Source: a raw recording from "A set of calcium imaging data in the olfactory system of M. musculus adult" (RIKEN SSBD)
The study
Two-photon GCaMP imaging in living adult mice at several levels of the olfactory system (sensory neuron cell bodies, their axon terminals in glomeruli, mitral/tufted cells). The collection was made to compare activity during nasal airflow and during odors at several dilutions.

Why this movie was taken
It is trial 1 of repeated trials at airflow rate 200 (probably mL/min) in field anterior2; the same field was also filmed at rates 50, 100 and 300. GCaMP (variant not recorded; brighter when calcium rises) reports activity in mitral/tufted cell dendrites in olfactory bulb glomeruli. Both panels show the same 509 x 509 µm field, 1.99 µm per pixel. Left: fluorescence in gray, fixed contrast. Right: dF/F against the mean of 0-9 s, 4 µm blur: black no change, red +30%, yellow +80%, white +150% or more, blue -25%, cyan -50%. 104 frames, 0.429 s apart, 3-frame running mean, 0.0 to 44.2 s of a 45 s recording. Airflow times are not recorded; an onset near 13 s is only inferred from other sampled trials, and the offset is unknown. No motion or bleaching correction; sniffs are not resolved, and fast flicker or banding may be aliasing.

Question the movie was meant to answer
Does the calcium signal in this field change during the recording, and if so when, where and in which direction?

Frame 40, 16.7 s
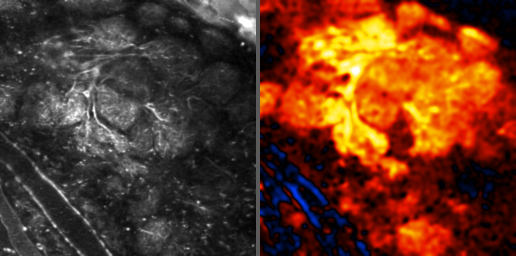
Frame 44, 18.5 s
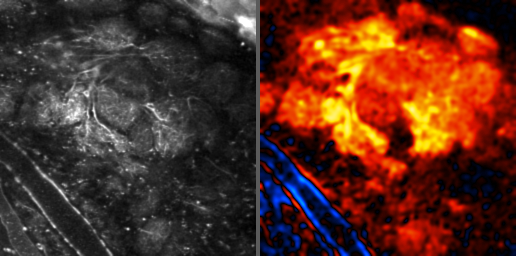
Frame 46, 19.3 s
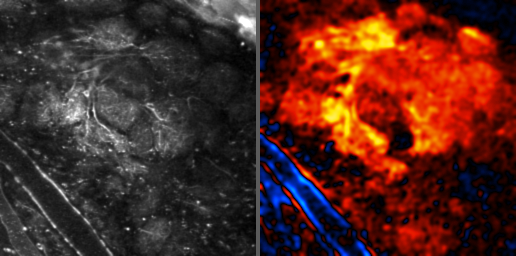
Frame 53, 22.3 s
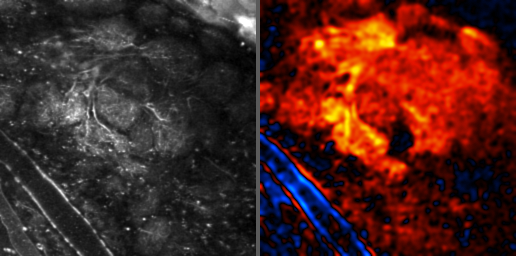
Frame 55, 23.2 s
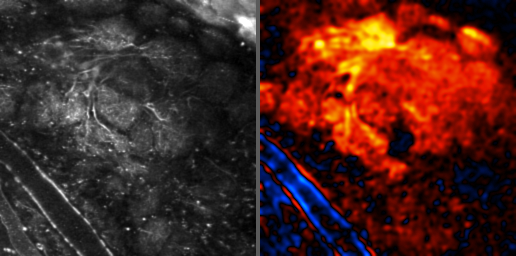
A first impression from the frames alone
The offset-active cell appears to occupy one of the dark holes seen during the response. From 16.3 to 24.0 s a small round hole beside the bright dendritic shafts stays near baseline while tissue around it is strongly active. The upper cell-like point that brightens from 24.9 s and stays bright to about 30.0 s lies at nearly the same place, to within a few micrometers by eye. An earlier note suggested such holes could be cells without GCaMP. This one would then contain indicator and be quiet during airflow, switching on only after common drive falls. That is a cleaner offset cell than one merely prolonging its response. Juxtaglomerular identity and release from inhibition are inferences. The notes report that its late peak recurs in repeat trials.

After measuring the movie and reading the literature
A cell that fires when airflow response ends
In one field of a mouse olfactory bulb, a single dye-containing cell stays out of its neighbours' response to nasal airflow, then brightens for several seconds as that response ends, in six of six recordings, and earlier in the one recording where the response was shorter.

Several tests this claim needs could not be run: airflow timing is not recorded, airflow duration was not varied at a fixed rate, and the cell was neither marked nor recorded electrically. So the cause is untested. What follows concerns one cell in one field.

When air enters the nose, most glomeruli in this field brighten, but one spot beside a dendritic branch point does not. The first reader proposed that this dark hole is the cell that lights up afterwards, and that it holds indicator. That is supported. A soma about 14 um wide is visible there before airflow, about 2.4 times brighter than its surround. The darkest point and the late peak are 2-4 um apart. The hole is wider than the cell, so outlines overlap only partly (IoU 0.29-0.51).

The late rise is present in 6 of 6 movies at the same position. In the four rate-200 trials the cell stays within 0.03 of rest at 17-23 s while its ring is +0.65 to +0.71, then averages +0.89 to +1.46 at 26-29 s. Nothing comparable occurs before airflow (maximum 0.14).

Some measurements go the other way. The cell's trace does rise early (+0.26 to +0.45), and it is not flat at rates 300 and 50. Its share of surround light there equals that of inert sites, so bleed-through is the simpler reading, though a small response is not excluded. The same control removes any claim of suppression. Tissue structure is somewhat altered at 27-29 s, but more so at 18-22 s when the cell is flat. Axial motion is not measured.

Processing matters in known ways. The 3-frame average blurs times by about 0.4 s; dF/F deepens a hole over a bright cell, but the hole also exists in raw change (-1 to 2 units against 24-26 in the ring); saturation hides the true peak. None would create a late rise seconds long at one soma.

The most informative movie is the single one at rate 50. The surround ends about 8 s earlier and the cell follows, peaking at 20.6-21.0 s. Peak lag behind the ring's fall stays 3.9-5.2 s in all six. This argues against a fixed delay from onset, but cannot separate the end of air from the decay of drive.

Only 1 of 38 holes behaves so. OFF juxtaglomerular cells with duration-dependent timing, and rebound in inhibited ones, are already known for odours (PMC3578271). What remains is an airflow example. Whether the source paper, which was not found, shows it is unknown.

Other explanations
1. Delayed excitation from another late-active source (neighbouring late glomerulus, feedback) instead of release from inhibition: about 30%, same cell behaviour. For: another cell and glomeruli also become active late. Against: the nearby glomerulus outlasts the cell. Not excluded.
2. Delayed or prolonged ordinary ON response: about 5%. Against: core near 0 for 6 s in 4 rate-200 trials; the shift at rate 50 (1 movie). For: the early bump, if not bleed-through.
3. Focus or motion bringing a bright cell into view: about 4%. For: structure correlation is reduced at 27-29 s (0.84-0.92) and axial motion is unmeasured. Against: correlation is lower still (0.74-0.80) at 18-22 s when the cell is flat; at rate 50 it is only mildly reduced (0.92-0.93) at the cell's peak; lateral drift is 0.45 px or less, simulated effect 7% or less; five inert bright sites change by -0.25 to +0.16 in the same window.
4. Two objects, an unlabelled hole overlapping a late cell: about 5%. For: IoU 0.29-0.51. Against: a bright soma sits at the hole before airflow.
5. Glia: about 4%. Against: compact trial-locked soma, field recorded as M/T GCaMP; no marker.

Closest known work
Nearest: PMC3578271 (2013, juxtaglomerular neurons in vivo; passages opened). Same: OFF juxtaglomerular cells (3% of responders), OFF latency growing with odour duration, INHIBITED cells (12%), rebound firing in 4 of 7 recorded. Differs: odours, OGB-1/Fura PE3 dyes. Left as new: an example with airflow, repeated in 6 of 6 trials, and earlier in one trial with a shorter surround response.
PMC4219419 (2014; passages opened). Occasional mitral off-responses, rare in glomerular interneurons, none detected in almost 1000 external-tufted-cell-odour pairs. Odours only.
PMC6597857 (2019; passages opened). Clean-air inhalation suppresses 21 of 231 superficial tufted and 2 of 89 mitral cells. Same: air alone. Differs: single inhalations, no OFF response in the passages read.
PMC6620393 (2019; passages opened). Vasopressin superficial tufted cells inhibited by nerve stimulation; rebound spiking in 9 of 23 after current steps. Rat slices.

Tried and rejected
Suppression below rest: a 0.5 x ring correction gives -0.11 to -0.16 at rate 200, but inert sites give similar ratios, so not claimed. Holes in general as quiet OFF cells: 37 of 38 lack a comparable rise. Lower cell as a pure OFF cell: its core already rises 0.51-0.70 at 13.7-15.5 s in the rate-200 trials.

